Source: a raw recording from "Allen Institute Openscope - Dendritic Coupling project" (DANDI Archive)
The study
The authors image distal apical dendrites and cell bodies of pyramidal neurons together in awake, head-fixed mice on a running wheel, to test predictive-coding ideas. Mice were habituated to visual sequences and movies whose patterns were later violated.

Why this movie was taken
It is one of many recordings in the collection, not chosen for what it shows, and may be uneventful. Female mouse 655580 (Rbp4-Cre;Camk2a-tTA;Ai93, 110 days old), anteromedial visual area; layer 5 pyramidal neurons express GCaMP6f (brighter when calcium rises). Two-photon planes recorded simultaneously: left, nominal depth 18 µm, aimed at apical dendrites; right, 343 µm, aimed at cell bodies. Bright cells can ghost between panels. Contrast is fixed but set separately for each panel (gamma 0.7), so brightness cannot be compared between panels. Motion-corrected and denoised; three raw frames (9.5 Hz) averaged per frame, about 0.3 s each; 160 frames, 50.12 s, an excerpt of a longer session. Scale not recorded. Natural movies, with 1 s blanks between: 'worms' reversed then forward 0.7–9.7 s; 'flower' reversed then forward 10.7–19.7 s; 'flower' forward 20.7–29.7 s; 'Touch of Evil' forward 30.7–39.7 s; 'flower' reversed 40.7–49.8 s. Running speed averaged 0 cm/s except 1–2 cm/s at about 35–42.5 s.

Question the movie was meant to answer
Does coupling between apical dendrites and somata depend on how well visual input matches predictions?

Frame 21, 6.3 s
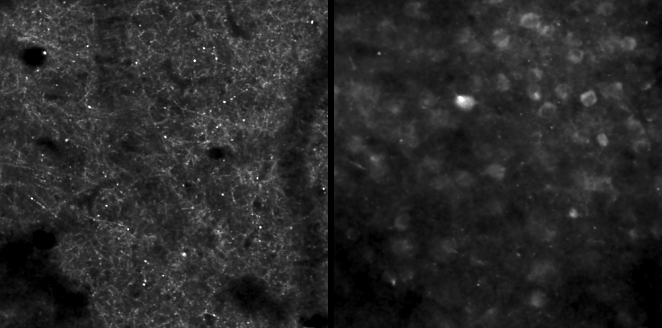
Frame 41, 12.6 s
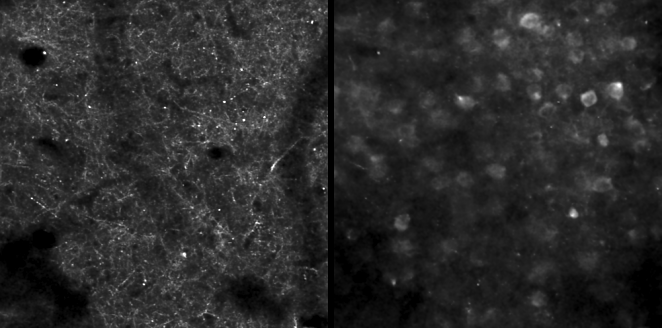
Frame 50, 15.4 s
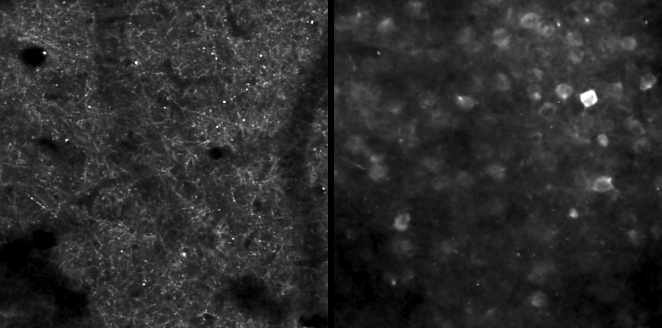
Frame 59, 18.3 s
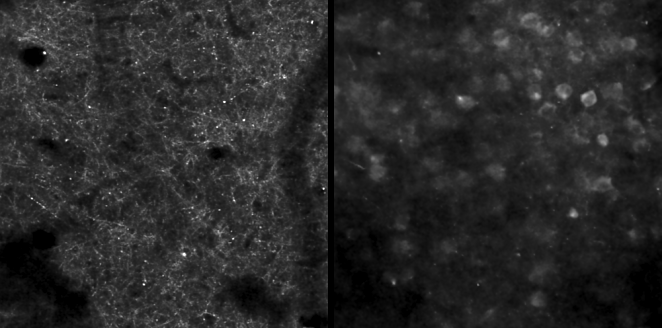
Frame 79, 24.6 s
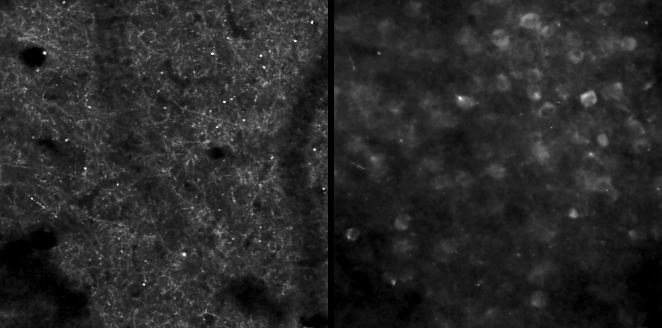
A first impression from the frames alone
One tuft segment lights with every burst of one soma, including a renewed burst on an already high baseline. Seen: the segment lights with the soma at 3.8-4.1, 27.7, 32.2-32.8 and 34.0 s, with smaller matches at 0.9 and 47.6 s, and is otherwise dark. It lies at a different lateral position from the soma and has a different shape, so a ghost between panels is unlikely. Established: backpropagating spikes and dendritic calcium spikes can link soma and tuft. Inference: this is the best candidate for a same-cell pair. It repeats across worms, flower and Touch of Evil clips, so the link is not tied to one clip.

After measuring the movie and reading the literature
One dendrite segment flashes with one cell body
In 50 seconds from one awake mouse, a short piece of dendrite near the brain surface lit up at all five large calcium bursts of one deep nerve cell and went dark between them while the cell body stayed partly lit, probably because both belong to the same neuron, although no connection was traced.

The decisive test, tracing the apical trunk from soma to tuft, cannot be run on these two planes, and the same pair could be tested in none of the five other movies. What follows is one candidate pair and five large events in 50 s, 480 of 37,455 raw frames.

Layer 5 neurons send an apical dendrite to the brain surface. A short superficial segment (about row 33, column 141) flashes at all five large bursts of one deep soma, at 0.9, 3.8, 27.7, 32.2 and 34.0 s. Rise-to-rise correlation is 0.90 against a shift maximum of 0.28, and 0.85 against 0.36 without the 27.7 s event. Choosing the best superficial pixel for this soma from the first half of the movie lands on the segment, which predicts the second half (0.78 against 0.48); 2 of 49 somata pass this test in both directions.

Several measurements count against a perfect link. The 47.6 s match is a different process crossing the site, and the soma's small rise just after has no segment flash. At 41.9 s part of the segment brightens without the soma. A piece 205 px away also follows the soma but differs at 0.9 and 48 s, so a synchronous second cell is conceivable, and five branches join only at 27.7 s. The whole-map test alone was narrow, 0.85 against 0.81.

Ghosting and movement do not explain it: the segment is 68 px away, differs in shape and decay, is stronger in its own panel, and shifts are at most 0.1 px. The authors' denoising and the three-frame averaging can smear timing and decay over a few tenths of a second, so lead and lag are unreadable, but they should not create five matched flashes in separate places and planes (inference). Averaging could hide brief tuft events. The excerpt limits the count, and clipping rules out amplitude ratios.

Between 28.7 and 31.5 s the soma rim stayed at 19% of peak and the crosstalk box at 22%, with the segment at 1.7%. Crosstalk pixels picked to resemble the segment declined instead, and a 10-pixel subset showed nothing. That the soma outlasts the segment is seen in this one gap; lower-rate firing that fails to fill the tuft is inferred, and slow calcium clearance stays open.

Same cell is likely, about 75%. PMC6974354 already reports coupled large events, slower somatic signals and somatic events lost before the tuft in traced V1 cells. Only the setting is new. Candidate pairs in three of five other movies are unverified.

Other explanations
1) A synchronous second L5 neuron outside the soma plane, about 20-23%. For: five other branches light at 27.7 s but otherwise do not follow this soma (rise r -0.07 to 0.17); a distant piece at (240,281), about 205 px away, also correlates (0.79 without 27.7 s) yet is weak at 0.9 s (6 sd against 18 for the segment) and active near 48 s (16 sd), so it may be another cell that fires along; 15 of 49 somata find some pixel beating shifts. Against: such matches are rare among far-apart left-panel pixels (r>0.85 in 0.13% of 9,264 multi-rise pairs) and the segment has no large miss.
2) Soma ghost (under 2%). Against: 68 px away, another shape, decay 0.4-0.7 s against about 2 s, and peak 0.78 left against 0.19 right. Crosstalk is real at the soma's own spot.
3) Motion or focus (under 2%): shifts at most 0.1 px, focus r 0.93-0.95 at events.
4) Slow clearance or neuropil instead of firing for the plateau: open. Nearly flat rim (tau 10 s against 1.8-2.3 s in decays) and a small annulus rise (0.010 against 0.076) speak against it.

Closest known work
PMC6974354 (Francioni 2019, opened in passages) is nearest. Same: L5 visual cortex of awake mice, two-plane soma/trunk/tuft imaging, tuft transients almost always accompanied by somatic ones, slower somatic kinetics, about 40% of somatic events lost on the way to the tuft, with bursts or strong tuft input for coupled events. Captions of Figure 2 and Video 2 suggest comparable traces. Differs: V1, sparse and reconstructed cells, mainly GCaMP6s, planes 170 um apart, gratings or darkness. Left as new: only the setting, one untraced candidate pair in AM, dense Rbp4 labelling, GCaMP6f, planes nominally 325 um apart, natural movies. Beaulieu-Laroche 2019: not opened, known only as cited in PMC6974354. PMC10860604 and PMC10192216 (opened in passages): same project family, single planes, no same-cell pairs. PMC13537764: abstract opening only.

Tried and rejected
Raw correlation map: dominated by crosstalk at the soma's spot. Saturated soma centre: replaced by rim and crosstalk box. Best-of-map test over 49 somata: too permissive, 15 pass and the target itself only narrowly (0.85 against 0.81); replaced by the held-out test. Pair in 838: soma without bursts, identity uncertain; the script failed after the map test, so homologous-site traces were not obtained. Not possible here: trunk tracing, full session, direction at sub-frame time. Amplitude ratio by clip or violation: not attempted, five events and clipped pixels.

